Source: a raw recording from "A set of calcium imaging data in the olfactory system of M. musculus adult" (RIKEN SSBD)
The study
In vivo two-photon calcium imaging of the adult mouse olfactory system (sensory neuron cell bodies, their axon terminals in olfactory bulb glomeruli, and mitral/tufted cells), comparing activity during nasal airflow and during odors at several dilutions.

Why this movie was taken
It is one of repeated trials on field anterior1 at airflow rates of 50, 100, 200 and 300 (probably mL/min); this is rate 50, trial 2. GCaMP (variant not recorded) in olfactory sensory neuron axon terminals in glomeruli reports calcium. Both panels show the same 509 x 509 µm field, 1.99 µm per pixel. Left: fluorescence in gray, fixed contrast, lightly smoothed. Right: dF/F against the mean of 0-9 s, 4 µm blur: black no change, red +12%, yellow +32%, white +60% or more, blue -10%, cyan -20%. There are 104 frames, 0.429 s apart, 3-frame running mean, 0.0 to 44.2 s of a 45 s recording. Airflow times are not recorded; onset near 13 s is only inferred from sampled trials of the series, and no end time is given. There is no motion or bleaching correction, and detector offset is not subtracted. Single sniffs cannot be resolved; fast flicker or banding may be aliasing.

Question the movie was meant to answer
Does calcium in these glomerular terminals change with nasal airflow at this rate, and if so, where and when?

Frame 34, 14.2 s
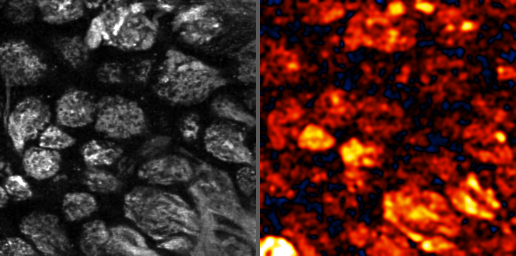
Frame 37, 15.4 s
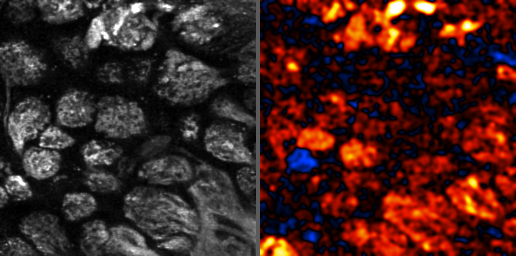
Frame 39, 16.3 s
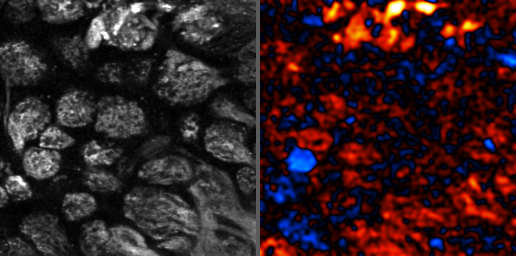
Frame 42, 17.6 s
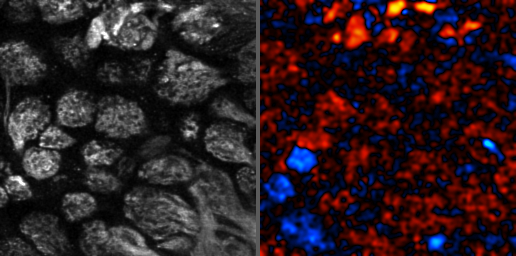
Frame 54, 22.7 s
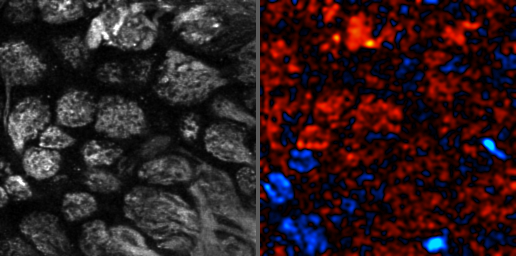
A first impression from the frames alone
One glomerulus loses terminal calcium for about 10 s while its direct neighbour is excited. Seen: the round glomerulus falls to about -10% across nearly its whole outline by 16.3 s, holds until about 19 s and reaches rest near 25 s. The touching responder stays raised. According to the notes, the dip repeats in the other rate-50 trials. Opposite signs across a shared border argue against a shared brightness change. Inference: these terminals had resting calcium entry to lose, so weak airflow may silence one receptor population, by receptor-level suppression (direct or through a trace odour) or by presynaptic inhibition. A bright, tonically active input with a negative airflow response would be a signed flow code rather than only a graded one. Its brightness alone does not prove high resting activity.

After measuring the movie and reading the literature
Airflow through the nose dims one smell-input cluster
When air is blown through one mouse's nose, the smell-sensing nerve endings in one small cluster in the brain dim for about ten seconds or more while the cluster touching it brightens, in all six trials opened; the cause is not known.

The cause could not be tested. Deciding between nose and bulb needs sensory-cell bodies in the nose or blocked GABA-B and D2 receptors; deciding between flow and odour needs filtered air; and a calcium-insensitive marker is missing. What follows is one glomerulus in one field.

It dims just after the inferred airflow onset in 6 of 6 movies opened. In this movie raw fluorescence falls to about -12% and regains its starting value near 25 s. Relative to two quiet glomeruli, which drift upward, it reaches -17% and is still about -7% at the end, so recovery is incomplete or mixed with drift. Pre-onset windows never fell more than 3.5%. The sign flips across the shared border within one 6 um step. Averaging, reference choice, offset and clipping do not create the fall. A small axial shift is not excluded: texture correlation drops somewhat and the lower part of the outline dims only half as much.

The neighbour's excitation is brief at rate 50: by 16-18 s it is only a few percent above quiet glomeruli, and its lasting red colour is largely shared brightening. So strong opposite signs last about 2 s, not 10.

Nor is this a property of weak flow. The mean dip is -10 to -16% in three rate-50 trials and -17, -21 and -30% in single trials at 100, 200 and 300. This grading does not generalise: of three glomeruli that dim in every movie, only this one shows a significant rate trend, and another is shallowest at 300. Dip size also follows the neighbour's mean response as closely as it follows flow, so grading cannot separate nose from circuit.

A fall in tonic input from the nose remains slightly favoured, because the dip outlasts the neighbour in 3 of 3 rate-50 trials and shows no initial excitation. Flow suppression, trace odour and ambient-odour washout all fit. Lateral presynaptic inhibition is a serious rival.

The nearest paper opened, PMC7335155, reports inhibitory OSN responses to odours in mouse glomeruli. PMC3578271 earlier held that inhibited glomerular signals were postsynaptic. PMC13116878 supports airflow-dependent resting activity. What is left is the airflow case without added odour, and the probable source paper, which I could not open, may already show it. A robust, repeated observation, a new case of a known kind, with an open mechanism.

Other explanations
1. Presynaptic (GABA-B/D2) or other bulb-circuit inhibition driven by active glomeruli, about 33%. For: dip size tracks the neighbour's mean response; slight lag. Against: at rate 50 it outlasts the neighbour in 3 of 3 trials; PMC7335155 cites evidence that GABA-B presynaptic inhibition is largely intraglomerular. Slow interneurons could outlast the neighbour.
2. Within the nose-level 50%: ambient-odour washout, trace odour and mechanical suppression cannot be separated; washout also predicts a deeper dip with flow.
3. Reproducible axial shift, about 8%. Against: lateral drift at most 0.16 px, sharpness preserved (0.189 vs 0.195 main), border sharp. For: texture correlation drops, 0.976 vs 0.994 (main) and 0.883 vs 0.995 (rate 300), partly because the ellipse includes brightening neighbour edge; partial dimming of the outline. Not excluded without a second marker.
4. Blood absorption, shared brightness, bleaching, about 5%. Against: sign change within 6 um, partial recovery. For: trial 50_3 falls 10-14% in all glomeruli, and the late -7% in main could be slow drift.
5. Scan-row detector undershoot, under 2%.
6. pH effect on GCaMP, about 2%; untested.

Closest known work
Nearest opened: PMC7335155 (passages read): mouse OSN terminals and somata; inhibitory responses noted, more easily detected in glomeruli. Same: negative OSN-terminal signal. Differs: odours and mixtures at constant 100 mL/min flow. Left as possibly new: onset-locked dimming of terminals with airflow and no added odour, in one glomerulus.
Inagaki et al. 2020 Cell Rep, 'Widespread inhibition, antagonism, and synergy in mouse OSNs in vivo' (not opened; title from references): probably the nearest precedent of all.
PMC3578271 (passages read): odour-inhibited glomerular signals with mixed-cell OGB-1; argues a postsynaptic origin because receptor axon terminals had never shown them. Differs: odour stimulus, mixed label.
PMC13116878 (passages read): basal glomerular calcium partly airflow-driven; supports tonic activity. Differs: mixed-cell label, no airflow step.
PMC6597857 (passages read): clean-air inhalation can suppress mitral/tufted cells; postsynaptic.
PMC3027679 (passages read): nasal flow rate and deodorised air in rat; mitral/tufted spikes and LFP, not terminals.

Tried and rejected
- Lateral drift: raw -10.1 vs registered -10.0%.
- Choice of reference and detector offset: dip negative in 6 of 6 movies with no reference and with each of four references; an offset estimate from the darkest pixels changes it by at most 0.4 points.
- 3-frame averaging: every third frame, sharing no raw frames, gives the same fall (-10.4, -15.4, -15.9, -15.0% at 14.6-18.4 s). Averaging can blur onset by about one frame, not create the dip. The 9 s dF/F baseline is not used for relative values.
- Clipping: at most 1.4% of pixels in the glomerulus, more in baseline than dip; would shrink, not create, the fall.
- Chance: no placebo fall beyond 3.5%.
- Scan-row artefact.
- 'Only the bright glomerulus dims': two other segments dip in every movie; brightness vs change correlates at -0.08 over 27 segments.
- My own wider claim that suppression in general grows with flow: rejected; holds in 1 of 3 consistent dippers.
- Positive control: same measure finds the neighbour's +28 to +50% transients.

